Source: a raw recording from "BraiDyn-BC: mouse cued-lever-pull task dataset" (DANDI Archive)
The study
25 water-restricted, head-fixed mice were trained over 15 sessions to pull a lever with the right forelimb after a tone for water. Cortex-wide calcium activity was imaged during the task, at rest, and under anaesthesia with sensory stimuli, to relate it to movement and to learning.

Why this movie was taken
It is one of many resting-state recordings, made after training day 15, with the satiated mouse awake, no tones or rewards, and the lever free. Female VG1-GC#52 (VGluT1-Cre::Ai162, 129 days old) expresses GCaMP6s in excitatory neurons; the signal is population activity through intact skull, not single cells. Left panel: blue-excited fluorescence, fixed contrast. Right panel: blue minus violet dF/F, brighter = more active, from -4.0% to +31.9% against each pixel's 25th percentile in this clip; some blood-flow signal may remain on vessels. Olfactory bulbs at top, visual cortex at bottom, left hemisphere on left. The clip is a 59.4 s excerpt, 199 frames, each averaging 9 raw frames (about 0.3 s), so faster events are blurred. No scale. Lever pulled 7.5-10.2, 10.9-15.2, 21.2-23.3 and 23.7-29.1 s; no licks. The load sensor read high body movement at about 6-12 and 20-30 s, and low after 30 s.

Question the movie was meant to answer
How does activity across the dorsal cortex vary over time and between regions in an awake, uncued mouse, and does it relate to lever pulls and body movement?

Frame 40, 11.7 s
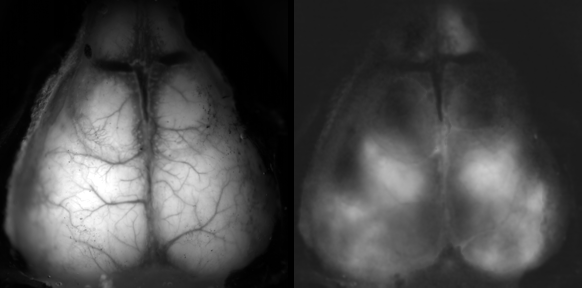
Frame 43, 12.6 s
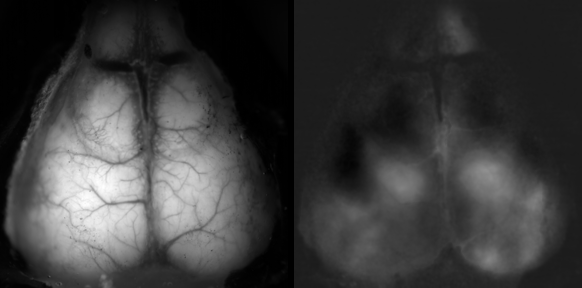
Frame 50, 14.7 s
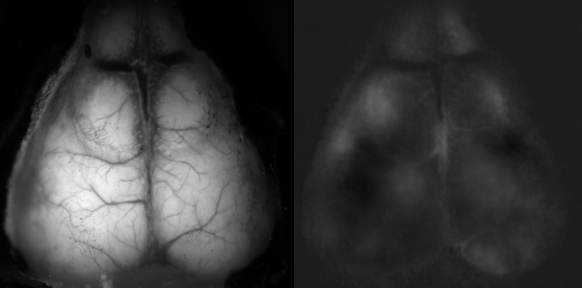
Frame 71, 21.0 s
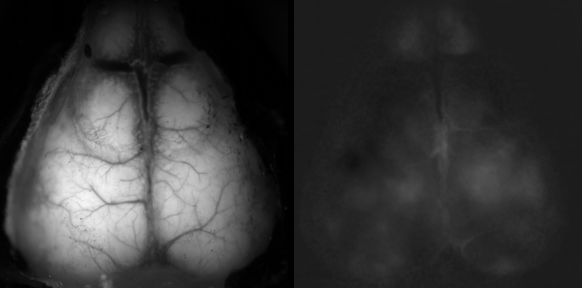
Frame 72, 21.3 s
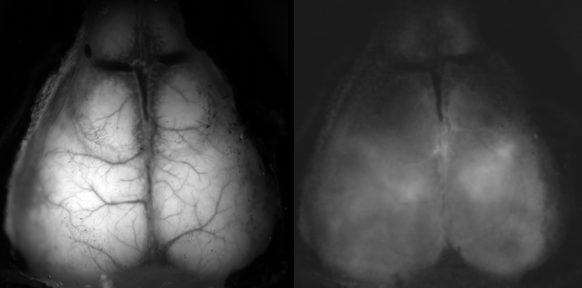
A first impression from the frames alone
A midline vessel-like signal switches on at the first pull, persists through the quiet gap between bouts, and is gone when the second bout ends. Seen: the midline turns bright by 8.4 s, with a thin branch into the right hemisphere. It stays distinct at 12.6-20.1 s, while cortex on either side falls to baseline and the load is low, and is still there at 28.8 s. By 30.0 s the same line is dark. The notes treat vessel outlines only as momentary motion, so this roughly 20 s two-state behaviour is unexplained. It does not follow the load or the lever, because both pause between bouts. Inference: the brain may sit in a slightly shifted position relative to the skull while the mouse holds one posture or trunk tone, or the sinus or pial veins may hold a changed blood volume. Either would be a slow body-state variable running beneath the neural signal, and it could bias the dF/F of nearby medial cortex.

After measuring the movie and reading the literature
Brain's main drainage vein brightens during body movement
In five of five awake recordings from four head-fixed mice, the large midline vein of the brain brightened when the body moved more, probably because it held less blood; in one recording the change also lasted about 9 seconds of near-stillness and then ended within a second of a later movement bout.

Limits first. Vein width, oxygenation, axial motion, pressure and posture were not measurable, and raw violet frames are not in the movie. The cause below is therefore inference.

The blood-filled midline should be dark, and for most of this clip it is. As the mouse begins to move and pull, the mid and rear superior sagittal sinus and some joining veins become brighter relative to nearby cortex. They stay so through the quiet interval, then darken within about 0.9 s around lever release at 29.1 s. Midline minus flank in blue is 6.7 points in the lever-free gap against 0.2 +/- 0.7 at later rest.

Three corrections to the first reader. The lever was held until 15.2 s, so the lever-free gap is about 6 s and the low-movement period about 9 s. It is not a clean switch: it wobbles in bout 1 and sags through the gap (tau 12-17 s). And it does follow body movement.

Of the reader's two explanations, sideways brain shift fails. Vein darkness explains 26-32% of the fine pattern in the gap and shift about 1%; in frames that truly shifted, shift explains 37-53%. Reduced venous blood fits better. Violet, reconstructed and checked against offset error, brightens too: 2.7 points in the gap, 5.1 in bout 2.

The movement link holds in 5 of 5 awake movies from 4 mice: violet contrast rises with load (Spearman 0.47-0.84, circular-shift p 0.03 each). Sinus violet alone also rises, more weakly (p 0.03-0.07), and flank violet alone does not. Against a simple rule, only 19 of 37 pulls were followed by a rise above 1 point, one movie shows a strong darkening near 6 s, and the front sinus does not change. The one anaesthetised movie shows no such events. The long quiet plateau appears in 1 of 5 awake movies; two others hold shorter low-load stretches.

The vein changes two to three times more in blue than violet, so 1:1 subtraction leaves a false active vein, confined to the midline strip. The authors' regression is a different method and was not tested here.

The passages read of the dataset paper do not report this. The biology is largely known: draining and meningeal veins lose haemoglobin when mice start running (PMC11931294), most dural vessels constrict, and the meninges move toward the skull. One difference is open: there the early decrease did not scale with the movement.

Seen: vein-shaped, two-colour brightening that follows load. Untested: whether less blood, narrowing, squeezing or bracing causes it. Raw violet frames, body video and the full session would decide. I rate it a real, mostly known effect, useful as a caution about midline pixels.

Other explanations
1. Sideways brain shift giving vessel edges: about 2%. Shift model explains 0.5-1.6% in the gap, against 37-53% in truly shifted frames. Rigid registration hides whole-field shifts but cannot create this pattern.
2. Brain or dura moving toward the skull and squeezing the sinus: about 30% as upstream cause, compatible with the main explanation. For: running moves meninges toward the skull (PMC10942541); fast fluctuations; sharp release. Untested: no axial measure.
3. Changed oxygenation or flow without volume change: about 15%. Cannot be excluded with these two channels.
4. Neural light scattered from cortex: about 3%. Against: present with flanks near baseline, in violet, confined to vessels. For: sinus right-panel signal also rises with cortex during bouts.
5. Simple decay after each bout: rejected for bout 2 (gone in about 0.9 s); not excluded for the gap after bout 1 (tau 12-17 s).
6. Processing artefact: about 2% for the brightening. The false brightness of the right panel is itself a product of 1:1 subtraction.

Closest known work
Nearest: PMC11931294 (opened in parts), Eyre et al. 2025, awake mice on a treadmill, 2D optical spectroscopy. SAME: sagittal-sinus draining veins and meningeal veins lose total haemoglobin at movement onset; the meningeal decrease stays below baseline over the 5 s assessed. DIFFERS: locomotion, haemoglobin measured directly, window over barrel cortex. There the early decrease did not scale with locomotion size, whereas here brightness rises with load. LEFT AS NEW: movement around lever pulling, how it appears in blue-minus-violet GCaMP movies, and one long plateau with a sharp end.
PMC4181491 (opened): Gao and Drew abstract; most dural vessels constrict in locomotion (-11.2%). Single vessels. Their full 2016 paper was not found; PMC11931294 cites it for long-lasting dural constriction.
PMC10942541 (passages): meninges move toward the skull in running.
PMC13171100 (passages): a subset of dural vessels constricts with locomotion.

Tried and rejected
- In-plane displacement: no step matching the signal and no spatial signature, with a positive control.
- Contrast produced by flanks darkening: rejected, flank violet alone does not follow load in 5 of 5.
- Wrong camera offset: moving it by -500 or +500 units gives gap violet contrast 3.4 or 2.1 against 2.7, rest 0.4 each time.
- Dim-pixel damping: in the anaesthetised movie right panel on blue has slope 0.98 in the sinus and 1.03 in cortex, so reconstruction is usable there; 0.72 in the dark front sinus and 0.14 in the transverse vessel, so not there. The flat front box may partly reflect this.
- Averaging and excerpting: 0.3 s averaging cannot make a 9 s plateau, but blurs onset and offset to about one frame. The 25th-percentile baseline shifts levels, not steps. The clip is about 1 of 10 minutes, so how often plateaus occur is unknown. 8-bit coding of the left panel adds noise to the reconstructed violet.
- Wide bias of medial cortex: right-panel excess is 4-5 points within columns 142-151, 1 or less by columns 136 and 160, nil or slightly negative beyond. The worry holds only for the midline strip.
- Searches on brain motion, wide-field vessel artefacts and intracranial pressure gave nothing closer.

